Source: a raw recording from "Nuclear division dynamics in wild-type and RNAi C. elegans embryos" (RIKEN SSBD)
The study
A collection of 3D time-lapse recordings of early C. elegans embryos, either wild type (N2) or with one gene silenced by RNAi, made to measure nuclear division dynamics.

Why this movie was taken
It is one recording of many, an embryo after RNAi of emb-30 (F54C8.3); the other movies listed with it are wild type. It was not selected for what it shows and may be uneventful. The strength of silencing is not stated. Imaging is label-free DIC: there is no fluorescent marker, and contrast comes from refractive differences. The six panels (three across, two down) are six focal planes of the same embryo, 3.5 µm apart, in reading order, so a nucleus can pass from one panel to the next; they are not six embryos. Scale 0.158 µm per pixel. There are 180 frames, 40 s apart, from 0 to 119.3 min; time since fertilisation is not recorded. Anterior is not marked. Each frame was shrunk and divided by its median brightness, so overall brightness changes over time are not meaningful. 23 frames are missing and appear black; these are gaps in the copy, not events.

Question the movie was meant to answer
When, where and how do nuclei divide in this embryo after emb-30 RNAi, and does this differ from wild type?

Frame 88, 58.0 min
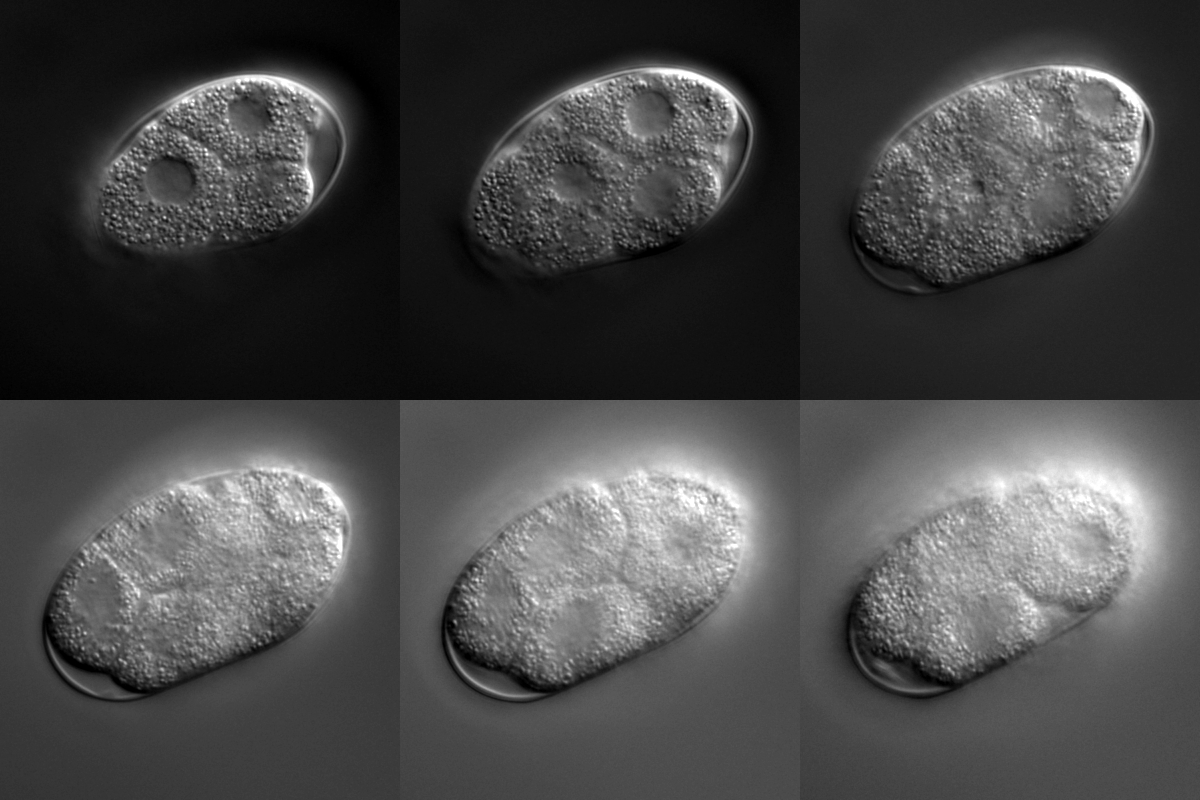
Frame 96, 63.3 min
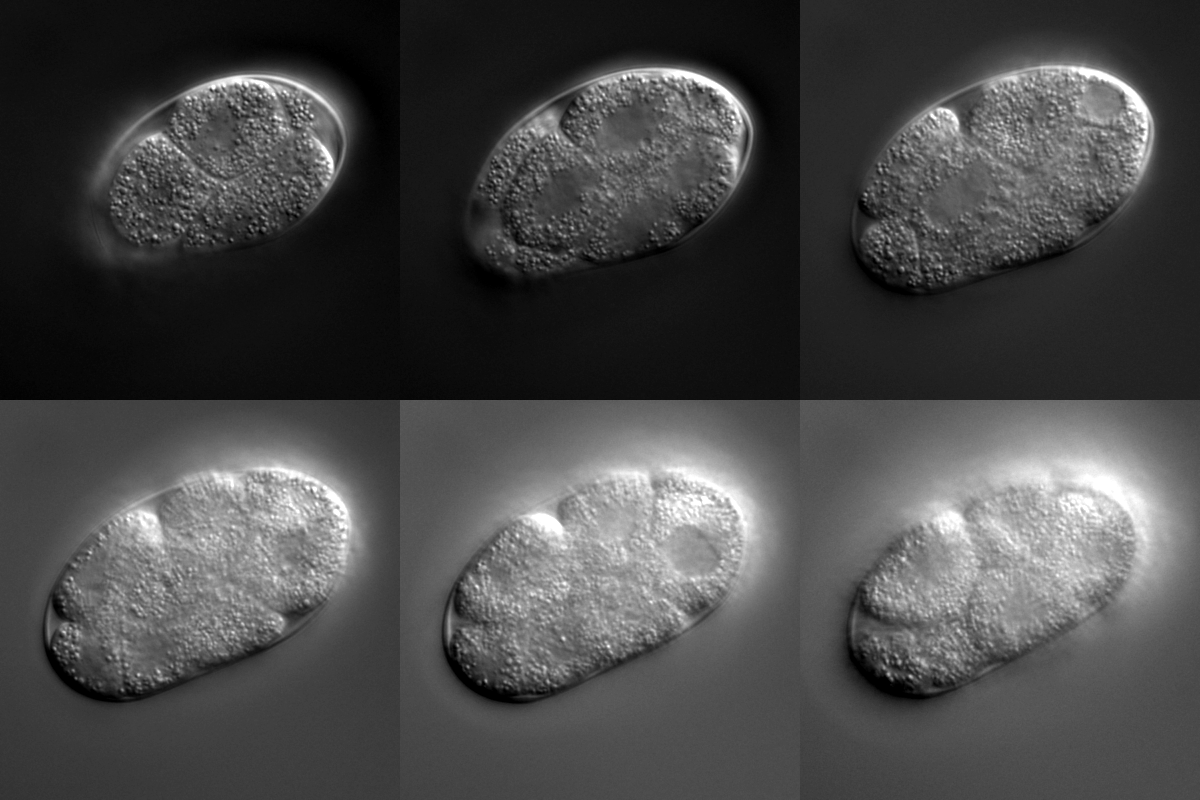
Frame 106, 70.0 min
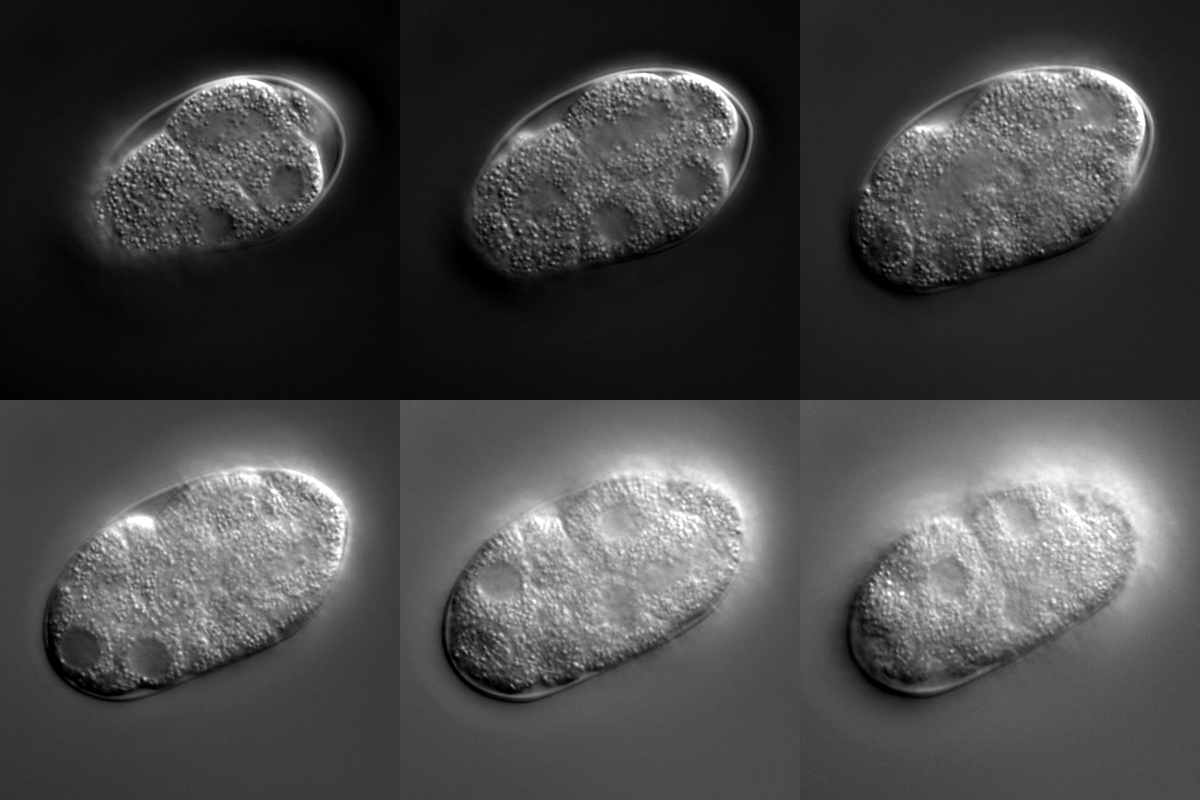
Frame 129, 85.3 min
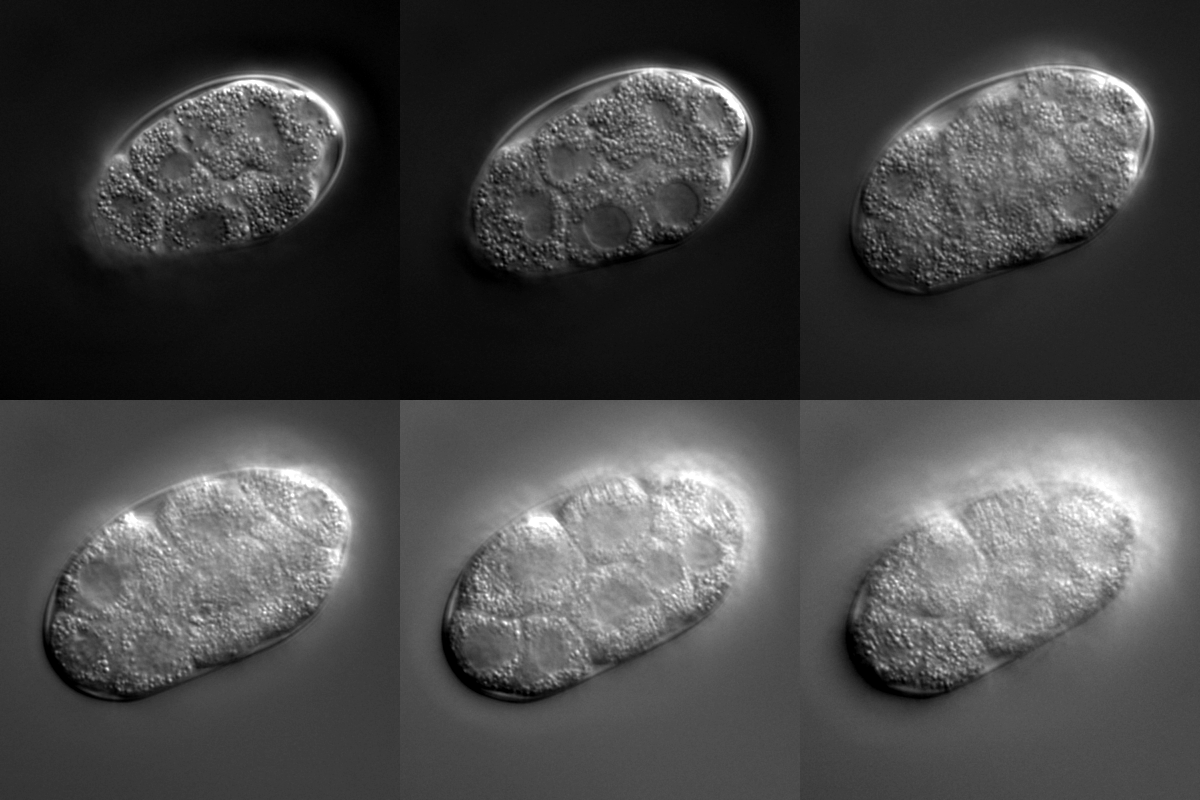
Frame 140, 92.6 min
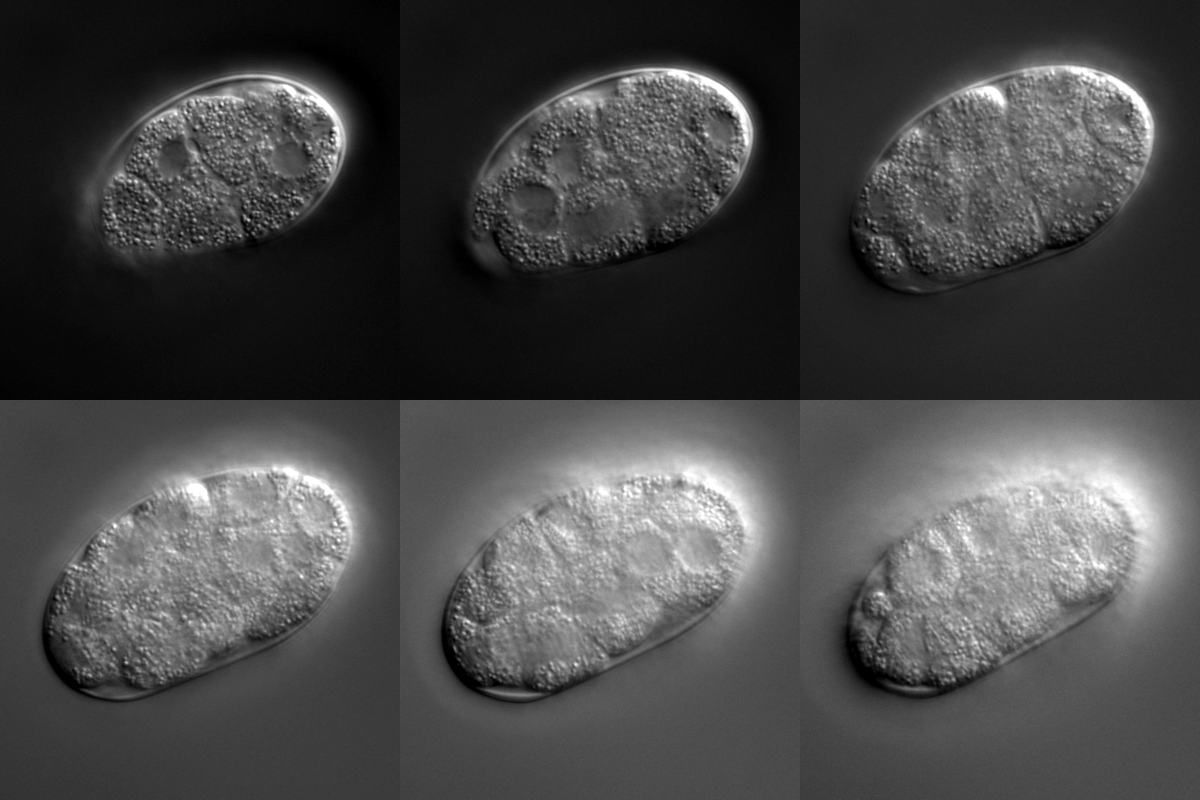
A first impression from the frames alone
One cell, presumed E, spends about 27 min without a nuclear outline while its neighbours divide on time. Seen: the nucleus is crisp at 61.3 min and lost by about 63. A granule-poor clearing persists in an undivided cell until smooth nuclear lobes return at about 90.6-92.6 min. Deep AB cells in the same embryo take about 4-6 min from nuclear loss to cleavage. Known: APC/C triggers anaphase and mitotic exit, and emb-30 encodes an APC/C subunit. Inference: partial loss leaves most cells above the threshold for exit, while E falls far below it, either from low APC/C activity or from a checkpoint that stays on. The striking point is how localised the hold is, after several apparently normal divisions of its ancestors.

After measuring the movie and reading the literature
Gut-founder cell held long in cell division
In the one worm embryo filmed with a weakened cell-division exit enzyme, the cell that founds the gut loses its nucleus on time but stays undivided for about 26 minutes by eye (at least about 17) instead of about 3, while its mother and sister cells are also held up, though for shorter times.

First, what could not be tested. There is one emb-30 RNAi embryo, so nothing here is replicated; no chromatin, tubulin or cyclin marker; no checkpoint depletion. The germline cells P2 and P3 were not timed. The automatic timer partly disagrees with the eye.

The first reader reported that E loses its nuclear outline for about 27 minutes while its neighbours divide normally. The long hold is there, in 1 of 1 E cells; the statement about the neighbours is not supported.

EMS divides along the long axis and its posterior daughter E is followed in the two upper planes. Its nucleus is crisp at 61.3 min, fading at 62.0 and gone by 63.3. An elongated clear zone then sits in one undivided cell. By eye, smooth nuclear edges return at 89-92 min and a boundary appears at 91-94 min. A nuclear-template score drops at the same moment but recovers by about 80 min; it may be scoring clear spindle cytoplasm, yet an early nucleus is possible. The safe statement is at least 17 min, about 26 by eye. In wild type, E takes about 3 min in 2 of 2 embryos where it was followed, one by presumed identity.

The delay is shared. EMS took 5-7 min and MS 11-13 min, against about 3 in wild type. C and the AB cells timed were milder, about 5-8 min. E and MS lose their nuclei almost together, so the difference lies in leaving mitosis.

The exit may be abnormal: the posterior product later holds a bilobed nucleus about 10 µm long, and no nucleus was identified in the anterior product. With planes 3.5 µm apart, neighbouring cells could mimic this, so failed segregation is inference. The panels are single planes, not projections; contrast processing could blur the time of nuclear return but does not explain a missing furrow.

Partial loss of the APC/C, of which EMB-30 is a subunit, is the likeliest cause. Low residual activity and a checkpoint kept on by an earlier chromosome error cannot be separated here.

The record gives no results and the source paper was not found. The nearest paper opened describes weak APC/C loss as a polarity defect; lineage-dependent checkpoint delay is known with a germline bias. Two key checkpoint papers could not be opened. What is left as new is a cell-by-cell gradient with a long E hold in one embryo.

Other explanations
1. Checkpoint-sustained hold in E, for example after a chromosome error in the slow EMS division. For: long hold then an odd nucleus. Against: sister MS also slow, though it could share the error. May act together with the best explanation; about 35% as a contributor. Test (mad-2/mdf-2 depletion) cannot be run here.
2. E-specific spindle failure by chance or off-target RNAi. For: one embryo. Against: EMS and MS slow too. About 15%.
3. Imaging or mounting damage. For: not excluded, no mock-RNAi control. Against: wild types imaged alike take about 3 min, and AB cells keep dividing. About 8%.
4. Hidden nucleus or furrow between planes, or wrong cell. For: 3.5 µm spacing. Against: tracked cell, clearing in two adjacent planes, nucleus about 7 µm across before loss. About 5% for a hold of at least 17 min; about 40% for the fate after 92 min.
5. Normally long E mitosis. Against: about 3 min in 2 of 2 wild types. Under 3%.

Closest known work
PMC1847674 (opened, passages) is the nearest: weak RNAi of APC/C subunit Cdc26, compared with weak loss of emb-30/Apc4, gives polarity defects; strong loss arrests at meiotic metaphase I. It cites Furuta 2000, whose title says EMB-30 is required for metaphase-to-anaphase transitions in meiosis and mitosis (not opened). Same: partial APC/C loss lets embryos cleave. What is left as new: cell-by-cell mitotic durations and a long E hold, in one embryo.
PMC13104992 (opened, passages): mitotic delay depends on cell volume, unattached kinetochores and fate, and is longer in germline cells. Differs: checkpoint activation, germline bias, not E.
PMC4501849 (opened, passages): RNAi screen of division timing; passages returned do not mention emb-30 or APC/C, and supplements were not seen.
PMC6014101, PMC4748171: tried, not in the open collection.
PMC2991249, PMC3411242 (cyclin B3 and anaphase timing; abstracts only): delayed anaphase from another component.

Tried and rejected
Nuclear template score as sole timer: returns early in E (80 min), noisy in MS and AB, so kept only as a floor. Wild types other2 and other5 as E controls: E not assigned, not counted. P3 timing and tracing the possibly anucleate left product: attempted, picture limit reached, not claimed. 'Only E is affected': rejected by MS and EMS.

